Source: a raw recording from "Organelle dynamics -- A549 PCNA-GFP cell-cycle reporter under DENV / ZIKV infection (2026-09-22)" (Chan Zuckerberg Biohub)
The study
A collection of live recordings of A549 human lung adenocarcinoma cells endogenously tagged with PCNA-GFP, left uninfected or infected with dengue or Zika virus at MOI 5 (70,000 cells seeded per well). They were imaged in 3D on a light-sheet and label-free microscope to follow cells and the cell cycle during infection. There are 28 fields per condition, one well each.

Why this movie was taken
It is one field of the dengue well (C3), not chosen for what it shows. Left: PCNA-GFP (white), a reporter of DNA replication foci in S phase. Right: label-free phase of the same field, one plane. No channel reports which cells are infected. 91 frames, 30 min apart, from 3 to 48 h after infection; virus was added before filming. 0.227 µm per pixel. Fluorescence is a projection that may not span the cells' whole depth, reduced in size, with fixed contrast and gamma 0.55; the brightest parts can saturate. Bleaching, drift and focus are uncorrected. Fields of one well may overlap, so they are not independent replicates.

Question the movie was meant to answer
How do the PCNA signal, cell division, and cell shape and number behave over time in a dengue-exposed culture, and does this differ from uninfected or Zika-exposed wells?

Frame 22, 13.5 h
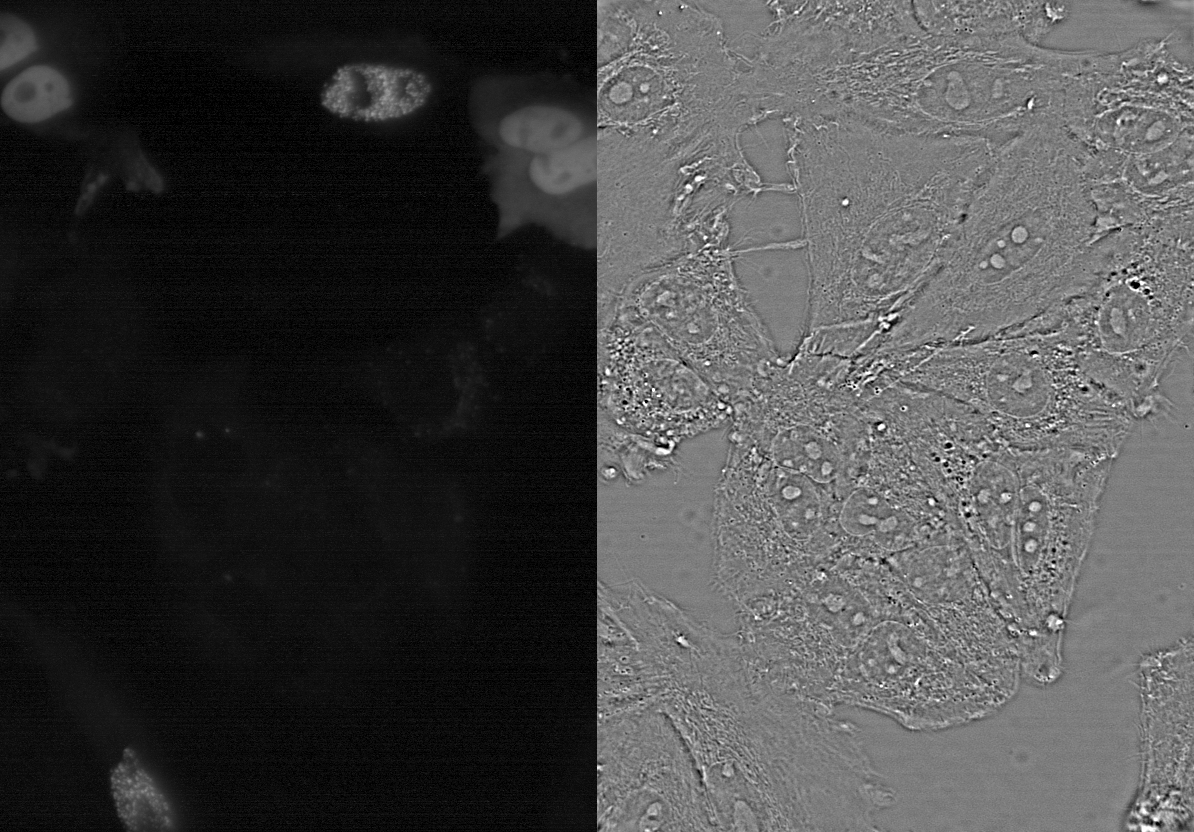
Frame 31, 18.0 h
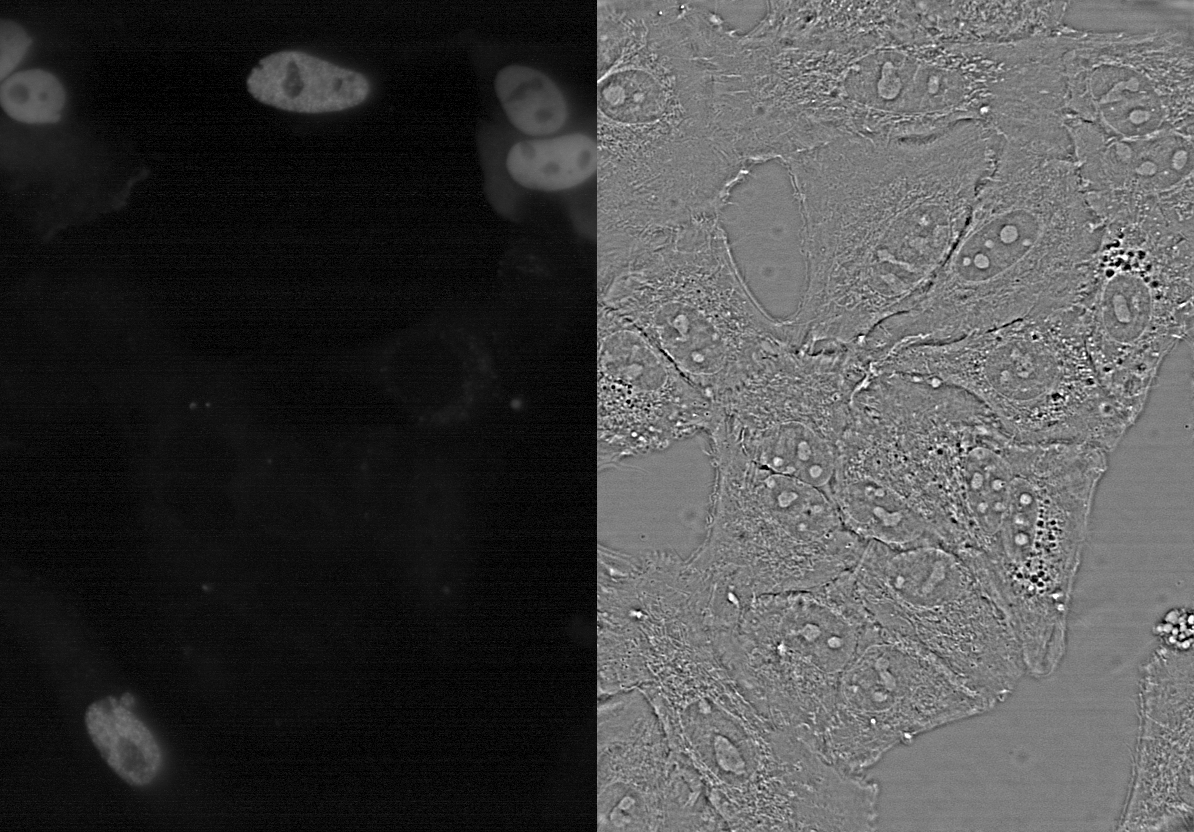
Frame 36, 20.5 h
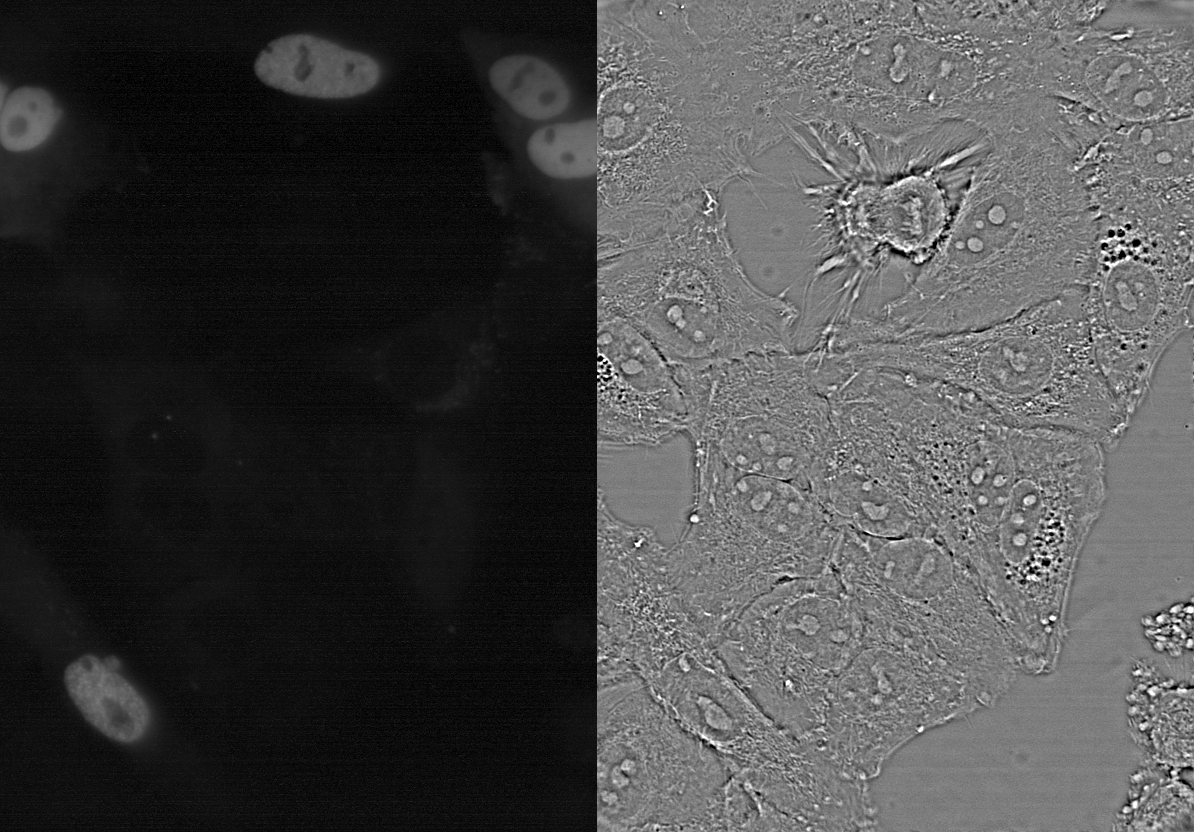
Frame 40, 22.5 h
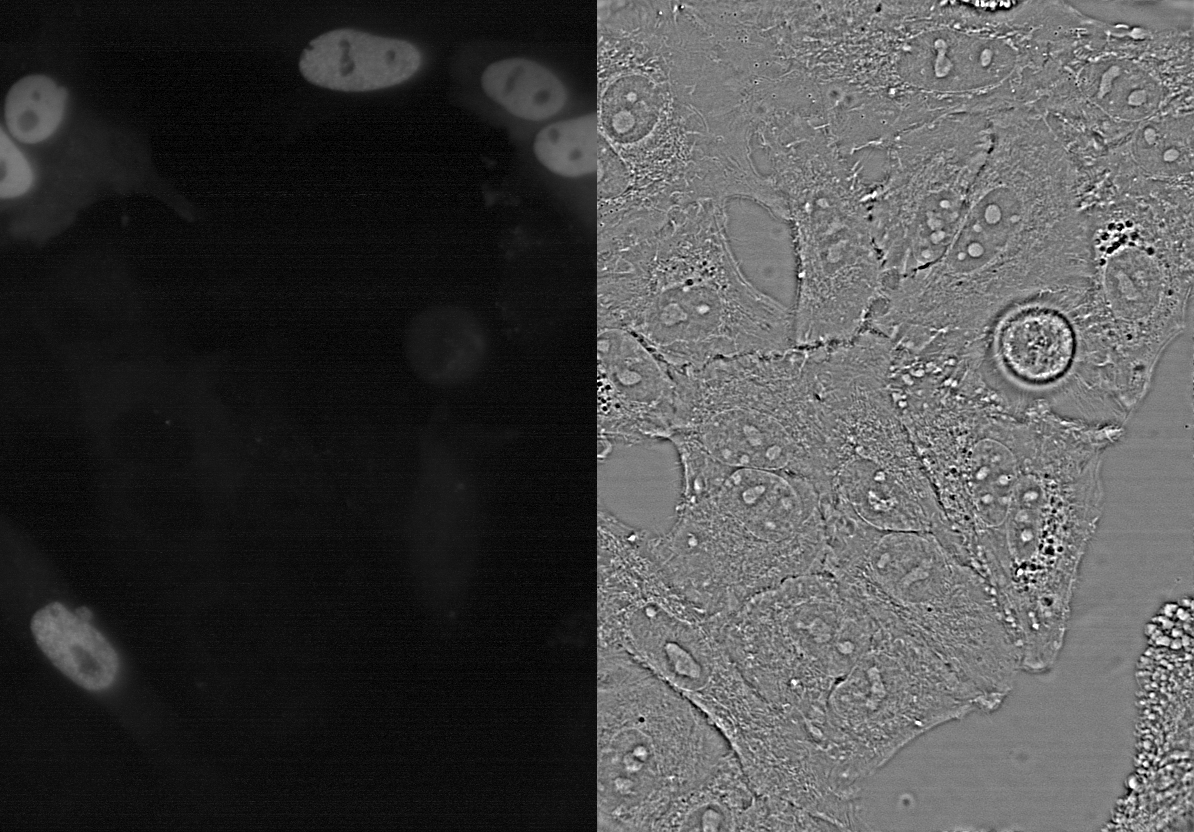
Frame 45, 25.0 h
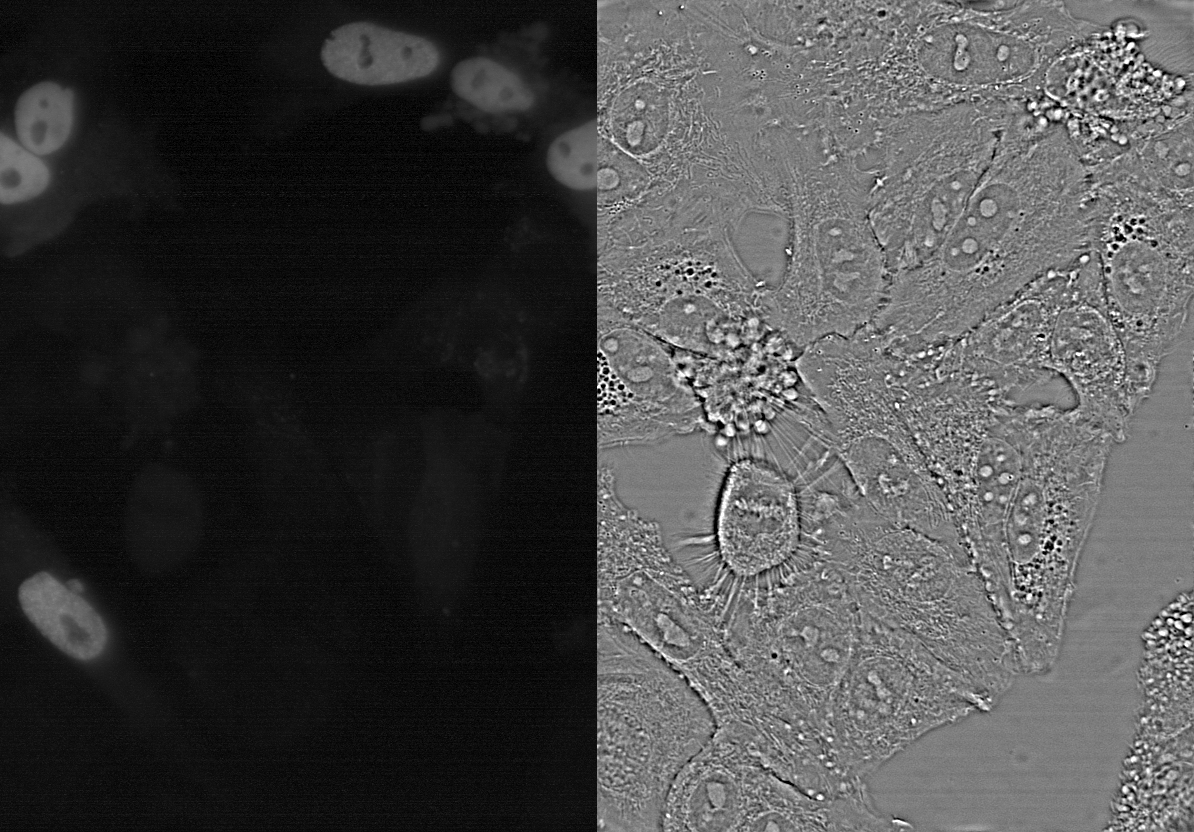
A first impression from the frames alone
Replication foci appear and then fade without the coarse late-S pattern. Seen: both nuclei go from smooth to finely speckled between 12.0 and 12.5 h. The foci then lose contrast in place. One nucleus is nearly smooth by about 18.5 h and the other by about 27 h, and neither shows the few large foci that the first S-phase cell showed at 8.0 h in this same field. Established: a normal S phase moves from fine to peripheral to large foci as heterochromatin is copied. Inference: forks stopped or clamps were unloaded part-way (checkpoint arrest, nucleotide shortage, virus-induced stress or light damage), or late S was brief and fell between frames. The first cell is an internal control, because it shows that this imaging can resolve late foci.

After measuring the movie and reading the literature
Replication spots fade early in dengue well
In three fields of one dengue-exposed well, 6 of 6 scored cells that began S phase 11.5-20 hours after infection lost their replication spots without showing the normal late pattern, whereas 7 of 7 scored complete S phases in two uninfected fields showed it; whether DNA copying really stopped, and whether the virus is the cause, was not tested.

Three things should be said first. No DNA content, EdU, damage marker or infection marker exists for these cells; only projections could be examined; and there is one well per condition. Whether DNA synthesis stops, and whether dengue causes it, is therefore untested.

A normal S phase moves from fine PCNA foci to later, distinct patterns (PMC3447815), and here uninfected nuclei end S with coarse bright foci before turning smooth. The first reader saw two nuclei in a dengue field begin this programme and fade before its end. Both do. The upper becomes speckled at 12.5 h, its foci score falls from 0.22 to 0.09 by 19.5 h, and it stays undivided to 48 h. The lower-left is weaker: edge-clipped at onset, and its absolute foci contrast stays about three times the pre-S value, so slow replication may continue there.

Across fields, 6 of 6 scored dengue S phases with onset at 11.5-20 h fade without a late rise (ratio 0.94-0.99), against 7 of 7 uninfected complete S phases with one (1.68-2.24); restricted to nuclei never clipped by the edge, 4 of 4 against 5 of 5. In the dengue well, 4 of 5 S phases already running by about 8 h do show the late rise, so imaging there can resolve it. Two more dengue nuclei, followed by eye, fade more slowly, over about 8.5 h and at least 10 h. Three faded nuclei followed for 23-30 h did not divide.

Against a simple story: nuclei enlarge during and after fading; nuclear PCNA dips modestly in three; one of six Zika tracks fades in the same way; and PCNA-negative cells in the main field still divide at about 20-40 h. The effect is thus claimed only for tracked PCNA-positive cells.

The projection could hide foci in unseen planes, and the gamma display was inverted before measuring. Neither easily explains why early cells in the same well show late foci and later ones do not, with edges still sharp.

The best reading is a cut-short or suppressed S phase, with PCNA leaving foci. Translation arrest, reported in dengue-4- but not Zika-infected A549 (PMC10653888), is a lead only. The nearest opened result is low-dose hydroxyurea erasing mid and late PCNA patterns in HeLa cells that later finish S (PMC3447815). New here is the dengue-exposed setting and its dependence on time. Ten searches found no such report, which is weak evidence of novelty. The decisive test is blind scoring of all 84 fields in 3D, a repeat well, and EdU, DNA content and NS3 staining on tracked cells.

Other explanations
1. Slow replication continuing below detection, late origins unfired, as with low-dose hydroxyurea: for, residual absolute texture in the lower-left nucleus, nuclear growth, slow fades of 8-10 h; against, top and C_3_0090 nuclei end near pre-S scores and do not divide. About 30% for some nuclei.
2. Normal but brief late S between frames: against, uninfected late S rises for hours and whole S lasts 10.5-20.5 h. About 3%.
3. Projection missing planes, focus or bleaching: for, the projection may not span the depth and stacks were not available; against, sharp edges, retained nuclear signal, unsynchronised fades, late foci resolved in 4 of 5 early cells of the same well. About 5%.
4. Light damage: for, repeated exposure; against, uninfected cells with the same timing complete S late in filming. Light plus infection not excluded. About 5% alone.
5. Well difference other than virus (density, medium, inoculum): for, one well each; against, early S phases finish there. About 25%.
6. Early dying: for, two dengue nuclei die soon after onset and many later; against, three faded nuclei stay intact 23-30 h. About 10% as sole cause.

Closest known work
- PMC3447815 (nearest; opened at keyword passages): live endogenous PCNA in HeLa; low-dose hydroxyurea causes loss of mid- and late-S patterns. Same: the late PCNA pattern is lost. Differs: drug, S lengthened, cells eventually finish and divide. Left as new: the loss in a dengue-exposed culture, dependent on time after exposure, without later division in the three nuclei followed.
- PMC11765805 (opened at passages): 10 mM hydroxyurea removes PCNA from foci within minutes, reversibly. Differs: hours here, no drug.
- PMC10653888 (opened at passages): dengue-4, not Zika, arrests translation in A549. No cell-cycle or PCNA readout in the passages read.
- PMC9093132 (opened at passages): Zika in neural progenitors gives DNA damage and unscheduled mitosis; different outcome, virus and cell.
- PMC9937006 (not opened, abstract): coronavirus S-phase arrest through polymerase delta.
- PMC9235186 (not opened, abstract): duck hepatitis A virus S-phase accumulation by flow cytometry.
- PMC6785130 (not opened, abstract): tick-borne encephalitis virus lowers host protein and rRNA synthesis.

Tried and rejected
- Missed late stage, focus loss, bleaching: tested by trace, edge sharpness and nuclear mean; unlikely. Other z planes could not be tested.
- First tracker merged nuclei with bright cytoplasm; replaced.
- Foci score is also high in dying nuclei, so dengue tracks 53, 55, 67, 75, 76, 82 of C_3_0008 were left out. A second rise in C_3_0008 track 9 near frames 41-42 (c about 0.11) was not scored as S; overlap with a floating dead cell is inferred.
- Limits of the statistic: the late/middle ratio is taken before c falls below 0.10, so low dengue values partly reflect that cut; the traces past it show no late rise apart from that track 9 bump. Uninfected mid-S also dips to about 0.12, near the threshold, so the 3-5.5 h durations are approximate.
- Episodes were chosen by trace and eye, unblinded. Some edge-clipped nuclei remain in both groups.
- The search on protein-synthesis inhibition and fork speed was refused.

